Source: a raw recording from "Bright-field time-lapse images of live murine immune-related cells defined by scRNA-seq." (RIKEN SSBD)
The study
The depositors filmed single live mouse cells in bright field, then isolated each with an automated cell picker and profiled it by single-cell RNA sequencing, which assigned its type. One set covers three cell lines (T cell, leukemia, hematopoietic progenitor), apparently imaged as a mixture (inferred from the file name); the other covers primary blood CD4+ T, CD8+ T and B cells.

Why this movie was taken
It is one of many recordings in a collection pairing a cell's appearance over time with its sequenced identity; it was not chosen for any event. This cell was typed as hematopoietic progenitor line. Greyscale transmitted light, Nikon Ti2-E, 20x objective, one focal plane, no reporter; brightness is optical contrast and depends on focus. 30 frames, 1 min apart, 0 to 29 min. The field is 32 x 32 µm, enlarged 4x (0.08 µm per pixel as shown), with fixed contrast and no averaging. The crop appears to be re-centred on the cell in each frame, so travel across the dish cannot be read. No treatment, stimulus or control is recorded; medium, temperature and substrate are unknown.

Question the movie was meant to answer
What do the outline, surface and internal texture of this cell look like over 29 min, and do they change?

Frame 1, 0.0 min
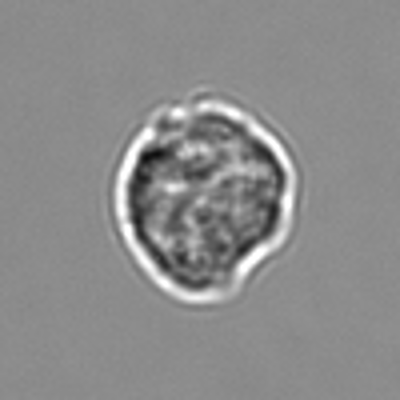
A single mouse haematopoietic progenitor-line cell is under observation, alive and apparently intact, with its surface slightly out of round. Progenitors of this kind grow in suspension: a large nucleus fills much of the cell, and mitochondria, vesicles and other organelles crowd the remaining cytoplasm. Beneath the plasma membrane, an actin-myosin cortex normally pulls the cell toward a sphere. Local weakening of the cortex or its membrane attachment lets pressure push out a bleb, while local actin assembly can push out a ruffle or protrusion.

Here the cell measures roughly 14 by 16 µm, large enough to suit a growing, cycling cell, though size alone cannot give its cycle stage. A continuous refractile border suggests a closed membrane. Two small bulges sit side by side on one flank, and a shallow concavity indents the nearly opposite side, leaving a blunt lobe beside it; cortical tension is therefore probably uneven, although one frame cannot separate blebs from ruffles or a fixed shape. The interior is coarsely granular without a clear nuclear outline, since organelles above and below the nucleus overlap it in transmitted light.

With no stimulus recorded, the movie probes spontaneous behaviour: whether these surface features turn over within minutes, and whether the internal texture rearranges with them.

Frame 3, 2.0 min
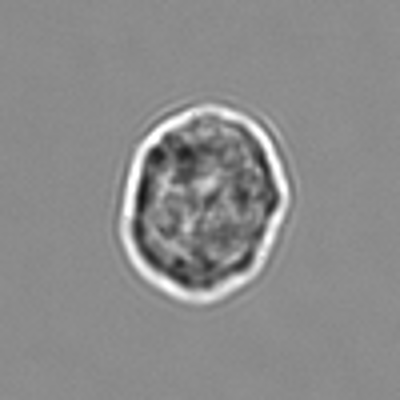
The progenitor is remodelling its surface within minutes: by 1 min both bulges have been lost from the outline and the opposite concavity has opened out, so neither was a fixed shape. Such quick turnover fits blebs pulled back as actin and myosin reassemble beneath the membrane, but actin-driven ruffles could fold back as fast, and frames a minute apart do not separate them.

The cell body also changes form. Its longer axis lies crosswise at 1 min and swings back by 2 min, when the cell is about 13.5 by 16 µm and one flank has a new blunt corner beside a slight inward dip. A pair of dark inclusions, possibly vesicles or droplets, stays near the same flank from 1 to 2 min, which favours the cortex deforming the cell over the whole cell simply rolling. Other granules rearrange, though small tilts or focus shifts could contribute. The unbroken border gives no sign of rupture.

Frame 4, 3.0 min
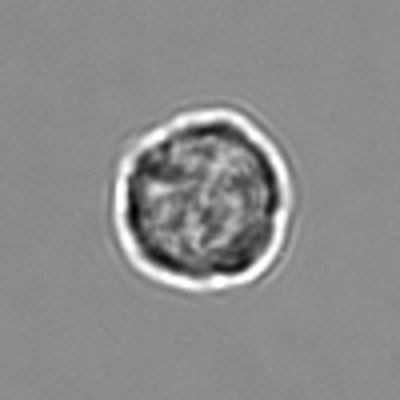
The progenitor rounds up while pushing out one broad, low bulge, so its cortex is relaxing in one place as the cell body shortens. The long axis drops from about 16 to 14.7 µm and the width grows to about 14 µm. This fits cytoplasm being redistributed within the cell; a single focal plane cannot show whether volume changed.

The flank that dipped inward beside the blunt corner at 2 min has now filled out into a smooth lobe, with a small notch at each end. Its interior is greyer and less granular than the cell centre. That favours a bleb here, because in other cells fluid cytoplasm enters a bleb ahead of the organelles. A broad ruffle seen face-on, or a small tilt, remains possible.

The dark inclusions stay near their original flank but now blur into one patch, through clustering or defocus, so wholesale rolling still looks unlikely. The border remains closed.

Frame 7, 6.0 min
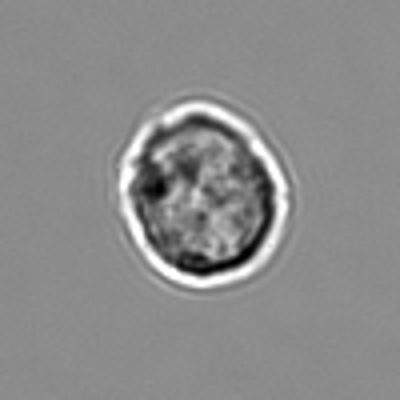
The progenitor keeps moving its bulges around its surface, with each lasting about a minute or two. The broad lobe present at 3 min has been drawn back by 4 min, leaving an almost round cell with one small point at a pole. By 5 min that point has flattened and a wide cap has swelled from the opposite pole, bounded by shoulders. At 6 min the cap is a narrower apex, and the straight flank beside it has filled out into a low lobe with a notch at each end.

A flank filling out between notches echoes the 3 min lobe and fits local cortical weakening followed by repair, though ruffling remains possible. The rounding was temporary: the cell is again longer, about 15 by 13 µm.

Two dark inclusions are separate again at 4 and 5 min, so their earlier merging was brief or a focus effect. At 6 min one is much darker, near the new lobe; it may have moved into focus. From 4 to 6 min the internal pattern shifts around the cell together by roughly 10° a minute, so the contents probably turn slowly in the plane. The inclusions stay recognisable throughout, which argues against the cell tumbling over.

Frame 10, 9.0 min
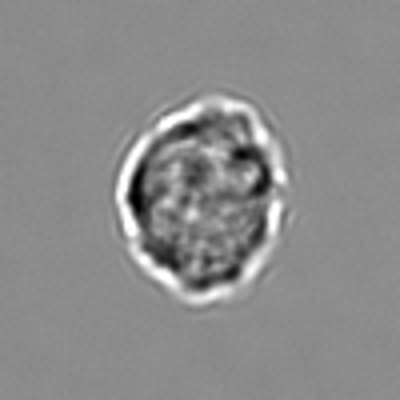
The progenitor now puts out its first slender process, which is more than the low swelling seen so far. By 7 min a spike roughly 3 µm long projects from the flank opposite the inclusions. At 8 min a knob about 4 µm across, with dark contents and a pinched base, stands at that site. A bleb inflating on a narrow neck could produce the knob, but a thin spike favours actin-driven extension, or a flat ruffle seen first edge-on and then face-on. A captured particle is less likely but not excluded.

By 9 min the knob has left the outline, and a dark hook around a brighter centre lies inside the same flank, farther along. This may be the process folded against the cell, a cup-shaped ruffle or a large vesicle; detachment of the knob also remains possible. The cell lengthens to about 16.5 by 13.5 µm and its surface becomes scalloped. The inclusions are indistinct at 7 min, so my argument against rolling is weaker.

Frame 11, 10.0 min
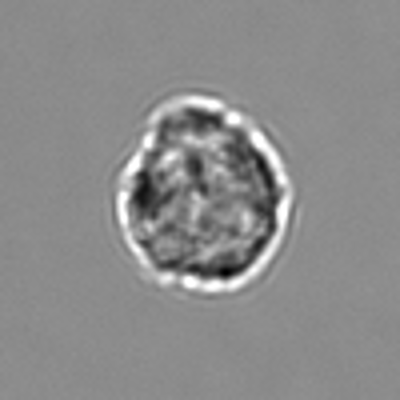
The progenitor has cleared the hooked structure from its flank within a minute and swelled a broad cap from one pole, so its surface activity has shifted to a new site. The cap is about 7 µm wide, with an abrupt shoulder on one side and a small break in the outline on the other. Probably the cortex yielded there and cytoplasm moved in, although a broad ruffle could look similar. Its dark, textured contents make it less like a fresh, organelle-free bleb.

The hook's rapid loss favours a transient fold or cup-shaped ruffle over a long-lived vesicle, although a vesicle could have left the focal plane. Only a slight point remains on that flank, so the frames cannot show whether a cup closed and took in fluid. The opposite pole flattens as the cell shortens to about 15.7 by 14 µm. A dark patch persists near the inclusions' usual flank, again weakly against wholesale rolling.

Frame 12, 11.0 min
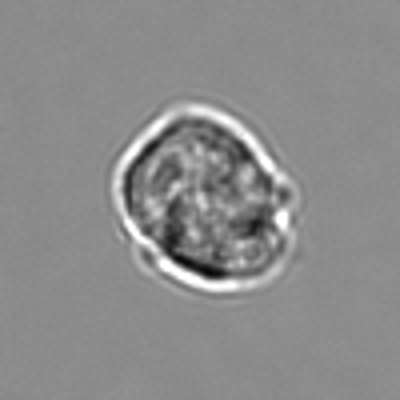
The progenitor pulls in the polar cap within a minute and puts out new protrusions around the opposite half, so surface activity has moved again. The old cap site is now a smooth, blunt corner between two fairly straight flanks, consistent with the cortex tightening there.

On the flank that bore the earlier spike and hook, the slight point seen at 10 min has become a knob nearly 3 µm wide. A bright cleft separates it from a broader, finely granular lobe. Repeated protrusion on this flank suggests a locally weak cortex or lingering actin activity, though chance is possible. A small, pale swelling also lies outside the bright border on the far side. It could be a fresh bleb or a thin ruffle partly out of focus.

The cell is now longest obliquely, about 16 by 14 µm. The dark patch has left its usual flank and the internal texture is extensively rearranged, so partial rotation is harder to exclude.

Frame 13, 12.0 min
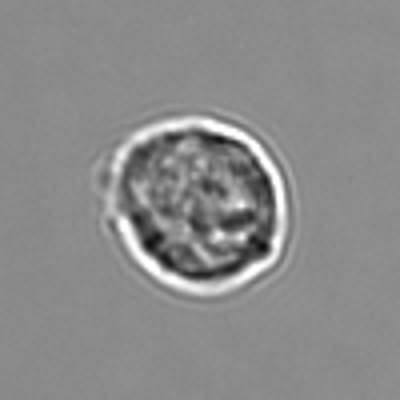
The progenitor draws in its knob and nearby lobe within a minute and becomes a smoother, shorter oval of about 15 by 13.5 µm, from 16 by 14 µm. The cleft between them has gone and that flank is now smooth apart from a blunt corner farther along, so the cortex has probably regained more even tension. It does not become as round as at 4 min, because the blunt corner and the opposite, active side still lie at the two ends of a longer axis.

Activity persists on that opposite side, where a thin, pale flap or bleb lies outside a weakened stretch of border. It sits several micrometres around the edge from the 11 min swelling, so it could be a new protrusion, a shifting ruffle or the same one carried by partial rotation.

Inside, a dark bar about 3 µm long lies near the earlier dark patch, arguing weakly against much rotation. Pale streaks now separate part of the granular centre from the periphery; they may mark organelle boundaries or membrane folds, but a focus shift could also reveal them.

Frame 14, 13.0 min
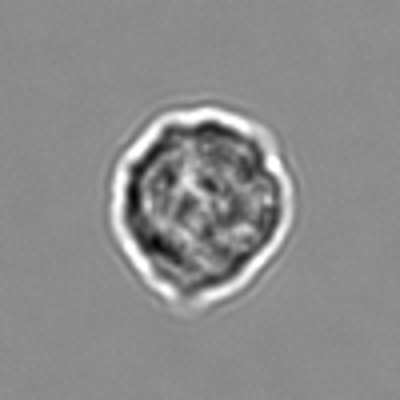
The progenitor stays oval but swings its long axis, so its cortex is yielding at new sites while it tightens at old ones. It measures about 16 by 14 µm, and its outline is roughly a tenth larger in area than at 12 min; flattening or a focus change could cause this without a change of volume. One pole has drawn out into a blunt point with a pale tip, where the bright border is interrupted for about 2 µm. This could be a small bleb or a thin ruffle; with the cell otherwise well outlined, the gap is weak evidence for a torn membrane. The pale flap has gone and that flank has a strong border again, consistent with withdrawal and cortical repair.

The blunt corner has flattened, while a sharp notch and low lobe have formed on a previously smooth flank, and shallow scallops mark the pole opposite the point. Tension is therefore probably uneven around much of the cell.

Inside, the dark bar has dispersed or left focus, and pale streaks now branch through the centre. A dark central spot and a peripheral patch stay nearly in place, which argues against much rotation during this minute.

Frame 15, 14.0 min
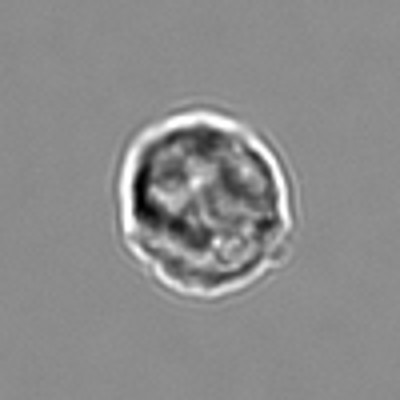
The progenitor smooths about half of its surface while its activity gathers around the pole that was pointed at 13 min. The notch, low lobe and most scallops have gone, leaving an even dome that suggests more uniform cortical tension there. The pale tip has been replaced by a cap about 9 µm wide under a restored bright border, so the earlier gap was not a lasting tear.

A step marks one edge of the cap. At the other, a small pale bleb or flap interrupts the border. The cell is about 15 by 13.5 µm, so the point was probably drawn in as its base broadened, although a broad ruffle or tilt could look similar.

Inside, dark material that lay against the flank now forms a band farther inward, with paler cytoplasm between it and the cap. A ring about 2 µm across near the flap may be a vesicle or membrane fold. The central dark spot is no longer distinct; the coarser texture may partly reflect focus.

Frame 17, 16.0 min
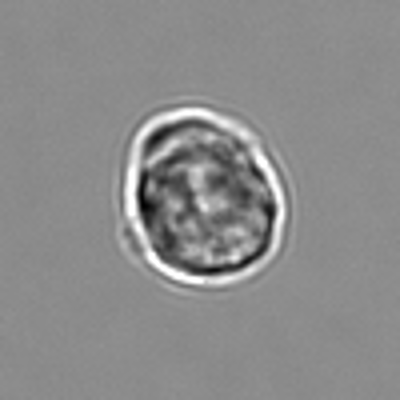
The progenitor pushes its surface out on two flanks, then tightens into a smoother, more compact oval. By 15 min the active pole has flattened. Beside it, one flank has swelled into a wide lobe with a faint border and a sharp notch at one shoulder, while a smaller, pale-filled lobe occupies the opposite flank. By 16 min both have gone from the main outline and the bright border is nearly continuous, so the cortex has probably regained tension there. The cell is now about 15 by 13 µm obliquely.

A pale flap about 3 µm long remains outside the border near the smaller lobe's site. It may be that lobe's remnant or a new thin ruffle.

Under the dome that stayed smooth, a bright arc now separates a dark, granule-poor crescent from the granular body. In other cells a bleb can expand ahead of the old cortex and leave such a boundary, but a membrane fold or focus shift could also produce it. The 14 min ring and inner band had already disappeared by 15 min, so neither was a lasting feature in this plane.

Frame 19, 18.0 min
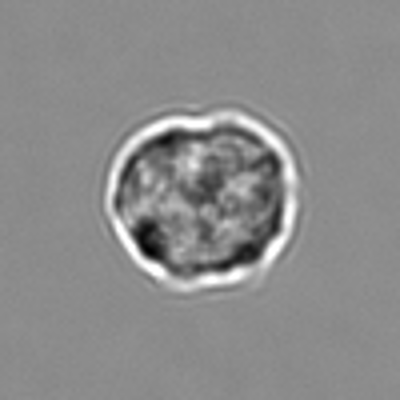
The progenitor enlarges its flank flap, withdraws it within a minute, then broadens and scallops its surface. At 17 min the flap swells into a pale pocket about 3 µm wide outside a still visible bright border. This growth argues against a mere remnant of the 15 min lobe and fits a bleb inflating or a ruffle extending. On the opposite shoulder, a low lobe pushes out where the border fades.

By 18 min both are gone from the outline. The cell widens from about 13 to 15 µm and shortens only slightly, so it may have flattened or turned; one plane cannot show a volume change. The long-smooth dome now carries a notch and the opposite pole is scalloped, suggesting renewed uneven cortical tension.

The arc and dark crescent had vanished by 17 min, so they marked no lasting boundary. A dark patch now lies inside the flap's former site, perhaps retracted material, but more likely inclusions that moved or came into focus.

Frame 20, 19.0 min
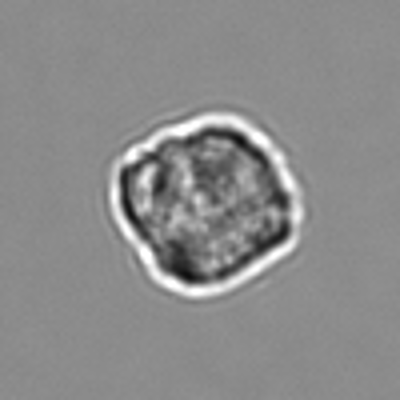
The progenitor smooths one scalloped flank and takes on an angular form, so its cortex is probably tightening along some stretches and yielding at others. The pole that was scalloped at 18 min is now a long, nearly straight edge. Away from it, the dome side carries shallow steps and a small notch beside a corner. A low bulge about 2 µm wide interrupts the bright border on another flank, consistent with a small bleb or thin ruffle.

The large dark patch has shifted roughly 3 µm along the periphery, and the dome's notch may have moved in the same rotational sense. This favours partial turning more than most earlier intervals did, but a pale streak near the corner stays almost in place, so internal rearrangement could also contribute. A dark bar now borders that streak, perhaps a membrane fold or organelle edge brought into focus. The cell measures about 15.5 by 14 µm, with no clear size change.

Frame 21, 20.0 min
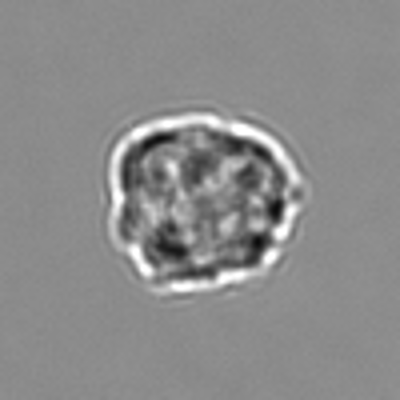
The progenitor reverses its surface pattern within a minute: its dome evens out while the opposite half breaks into small lobes, so probably the cortex tightens on one side as it yields on the other. The dome's steps and notch have gone. Across the cell, the long straight edge is now stepped and notched, and a low lobe with a faint border swells from the neighbouring flank between two indentations. The earlier straightening therefore marked no lasting stiff region.

Close to the low bulge seen at 19 min, a knob little more than 1 µm wide, with a dark centre, now stands outside the border. It may be that bulge narrowing, a new bleb or the tip of a thin process; an attached particle is also possible.

The large dark patch lies farther inward but at nearly the same angle, so the turning suspected at 19 min has not clearly continued. Paler cytoplasm separates it from the edge, and the coarser texture elsewhere could reflect organelle movement, tilt or focus.

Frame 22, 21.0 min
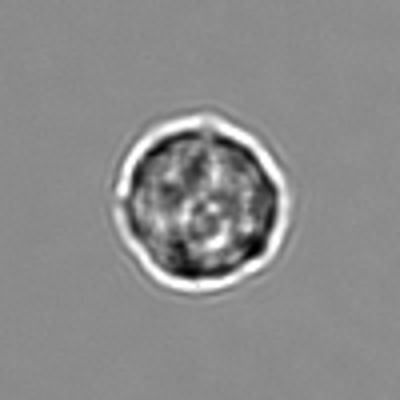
The progenitor draws in its lobes all around within a minute and becomes almost round, about 14 µm across from roughly 15 by 14.5 µm, so cortical tension has probably evened out over most of the surface. It was comparably round from 3 to 5 min and then resumed its activity, so this need not be a lasting change. The smaller outline could reflect deepening out of plane rather than volume loss.

The small knob is gone and its site is a smooth, closed border, which fits retraction, though detachment or movement out of focus remains possible. Some unevenness persists: a slight point at the dome's crest, a narrow break near an earlier notch and a shallow dip on the opposite lower flank.

Inside, bright spots and an arc enclose an area 3 to 4 µm across, possibly a vacuole, nuclear feature or membrane fold newly in focus. Two dark patches keep roughly their earlier angles, arguing against much in-plane turning during this minute.

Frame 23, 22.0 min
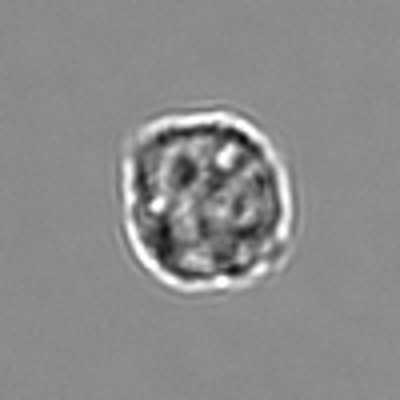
The progenitor keeps its near-round form for no more than about a minute this time. Its cortex probably tightens unevenly, squaring the cell to about 14.5 by 13.5 µm with two straighter flanks meeting at a blunt corner where the border fades.

A pale pocket about 2 µm across, with dark contents, now lies outside a broken stretch of border near the earlier shallow dip. It could be a small bleb or a ruffle; nothing indicates rupture.

The cell may also have turned by roughly 30°. Two peripheral dark patches, an inner dark body and the faint stretch of border can all be matched to 21 min features displaced in the same sense. These matches are tentative, but they favour turning more than the previous interval did.

The enclosed area has vanished, so it was not a lasting feature in this plane. Two compact bright spots, about 1 to 1.5 µm wide, now appear elsewhere; they may be vesicles or droplets brought into focus rather than newly formed.

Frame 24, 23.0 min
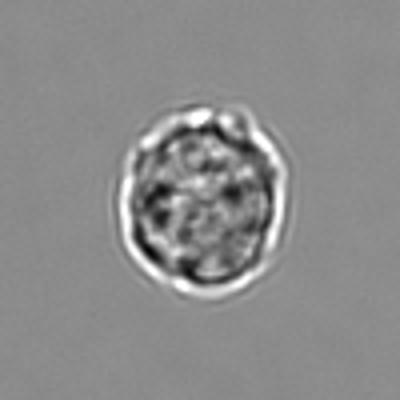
The progenitor withdraws one small pocket and pushes out another about a third of the way around its edge, so its cortex again yields locally while the rest of the surface rounds off. The pocket beside the earlier dip has gone, leaving a closed but faint border, consistent with retraction.

The new one, nearly 3 µm wide, stands beside a pole on a stretch that was smooth at 22 min. A dark boundary runs unbroken beneath it, separating it from the granular body. That fits a bleb lifting membrane off the old cortex, although a curled ruffle could look similar; its bright and dark contents do not settle this. The squared form has eased into an oval of about 15.5 by 13.5 µm.

The cell's contents have probably kept turning in the same sense as in the last minute, by about 35 to 40°: dark peripheral material shifts around the flank, and the interior matches its 22 min pattern far better after such a turn than without it. The match is imperfect, so internal rearrangement also contributes. Both compact bright spots have lost their earlier form, so they were transient in this plane.

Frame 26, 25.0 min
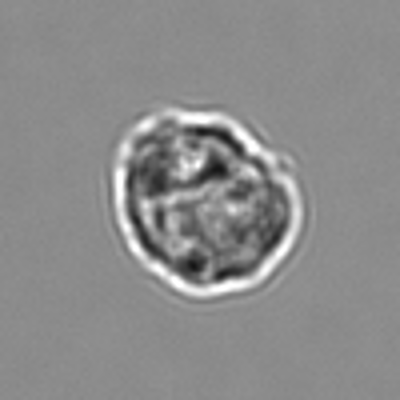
The progenitor draws its polar pocket in more slowly than most, then swings its long axis and tightens much of its border. At 24 min the pocket has narrowed into a dark-centred tip on a drawn-out corner of a 16 by 13.5 µm cell. By 25 min that pole is a smooth, blunt edge, and the cell is longest obliquely, at similar dimensions.

A knob about 1 µm wide now sits in a cleft beside a newly swollen, rounded lobe. It could be the pocket's remnant carried around the surface or a new small bleb or ruffle. The long axis turned the other way and a dark spot near the opposite pole stayed put, so the cell probably deformed rather than turned as a whole.

Inside, a pale band edged by dark material divides a coarse region from a finer-grained one. It may be a nuclear edge or membrane fold brought into focus; without matching indentations at both ends, it is not good evidence for a division furrow.

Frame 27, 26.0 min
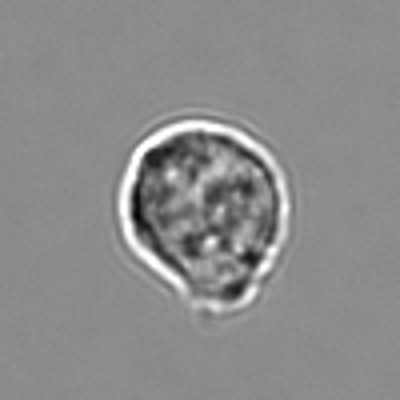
The progenitor becomes pear-shaped within a minute, concentrating its surface activity at one pole. It draws in the flank knob and rounded lobe, closes the cleft between them, and smooths most of its border into an even dome. From the opposite end it pushes out a blunt lobe about 5.5 µm wide, bounded by a notch on one side and a break in the border on the other. Contraction of the smooth cortex probably drives cytoplasm toward a weaker patch there. Dark material inside the lobe may be organelles pushed in from the body, but a curved edge can look dark by refraction alone, so a fresh bleb is not excluded.

A faint pale fringe just outside the break may be a small bleb or ruffle. In other blood cells, such asymmetry can accompany migration, but travel cannot be read here and earlier shapes did not last.

The pale internal band has vanished, replaced by scattered granules, further weakening any case for a division furrow. So complete a change probably includes tilt or a focus shift. The cell measures about 15.5 by 13.5 µm, with no clear size change.

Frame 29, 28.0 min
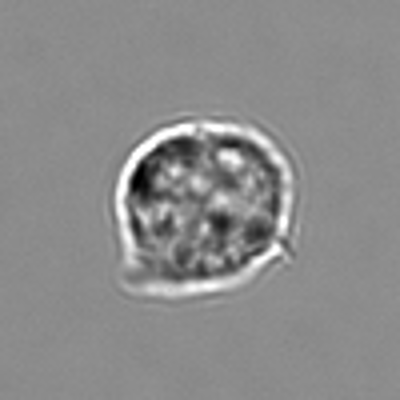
The progenitor squeezes its blunt polar lobe into a narrow process, then shortens and spreads it within a minute. At 27 min the process stands about 4 µm beyond a nearly round body, with a distinct neck and dark core, so the cortex probably tightened around its base while the tip pushed out. It resembles a uropod, the trailing knob of blood stem and progenitor cells migrating toward a chemokine (PMC2794375), but no stimulus or travel is recorded here.

By 28 min that side is a broad, flattened edge ending in a pale, granule-poor corner roughly 30° around the cell. The internal pattern also matches best, though imperfectly, after a turn of about 35 to 40° in the same sense. The corner is therefore probably the same protrusion, partly drawn in and carried round as the cell turned; a new bleb or ruffle spreading beside the old site is less likely. On another flank, a thin spike about 1.5 µm long beside a notch favours an actin-rich extension or a ruffle seen edge-on.

The dark core need not be organelles, because a narrow, curved process can look dark by refraction alone.

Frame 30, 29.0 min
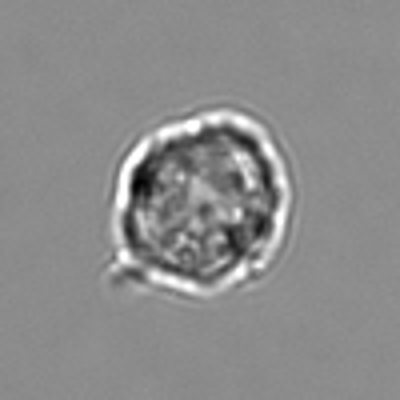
The progenitor draws its pale corner into a thin stub and roughens its formerly smooth dome, so the movie ends with its cortex still active. The stub, about 2.5 µm long and dark-cored, stands outside a nearly closed border, consistent with a bleb or ruffle being pulled in. It keeps the corner's position, so this one site has probably stayed active since the lobe of 26 min, longer than any earlier protrusion. The spike opposite has gone, leaving a split border with a small pocket that may be its folded remnant. The dome is now faceted with shallow dips, probably from uneven tension.

A dark peripheral patch holds its position, arguing against much in-plane turning. The centre is smoother, with a pale wedge and a small ring nearer one pole; a focus change could reveal these without organelles moving.

The cell measures about 14 by 15.5 µm, near its starting size. Over 29 min its outline and surface kept remodelling within minutes, with no clear division or rupture and no polarity lasting more than a few minutes. Its internal texture also changed, but movement, turning, tilt and focus cannot be fully separated.

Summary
A haematopoietic progenitor's shape reflects a balance between contraction of its actin-myosin cortex, internal pressure and local actin assembly. Here this balance probably kept shifting, so protrusions formed and disappeared around the cell, usually within one or two minutes. In other cells a bleb expands for about 10–30 s and retracts over 1–2 min (PMC4632591), so this pace fits blebs, although ruffles can be as quick. The bulges and concavity at 0 min were gone or opened out by 1 min. A broad lobe swelled at 3 min, a spike and knob projected at 7–8 min, and a polar cap formed at 10 min and was withdrawn by 11 min. The cell was nearly round at 3–5 and at 21 min, but activity resumed each time. A pocket at 23 min took about two minutes to draw in. A lobe at 26 min became a necked process at 27 min, and a corner and then a stub at probably the same site followed at 28 and 29 min. At 29 min the body measured about 14 by 15.5 µm, near its starting size. Most protrusions could be blebs or ruffles; the frames do not identify their molecular drivers.

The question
The movie answers the question partly. For outline and surface the answer is clear: the cell is a roundish to oval body, about 12.5–17 µm across, with a refractile border that is repeatedly indented, lobed or interrupted. It changes throughout, as 0, 10, 16, 22 and 29 min show, without visible division or rupture and without polarity lasting more than a few minutes. Its outlined area fluctuates by about 5% with no clear trend. For internal texture the answer is weaker. The interior stays coarsely granular, with no persistent nuclear outline, while dark patches, pale bands and the bright spots at 22 min come and go. Some of this is probably the contents turning in the plane, most clearly from 18 to 19 min; elsewhere organelle movement, tilt, rolling and focus shifts cannot be separated in one plane at one-minute intervals. Volume and travel cannot be read. Two other progenitor-line cells and a T-line cell from the collection also bulge and change shape within minutes, so this restlessness alone does not mark the cell's type.

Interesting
1. The cell's contents appeared to turn by about 20° from 18 to 19 min and, in the opposite sense, by 35–40° from 22 to 23 and from 27 to 28 min. Uneven protrusion could push a loosely held cell round, or fluid movement could do so. Confidence is fairly high for the first turn and low to moderate for the others. A nuclear label with rapid three-dimensional imaging would separate turning from internal rearrangement.

2. Protrusions took different forms: a spike at 7 min, a granule-poor crescent behind a bright arc at 16 min, and a pocket above a dark boundary at 23 min. The cell may use both blebs and actin-driven extensions. I am confident of the variety, only moderately of two mechanisms. Membrane and actin reporters, with Arp2/3 or myosin inhibition, could separate them.

3. A hook around a brighter centre appeared at 9 min and was lost by 10 min, on the flank where a process had stood. It could be a macropinocytic cup taking in fluid, or just a folded process. Confidence is low; fluorescent dextran uptake with rapid three-dimensional imaging would show whether cups close.

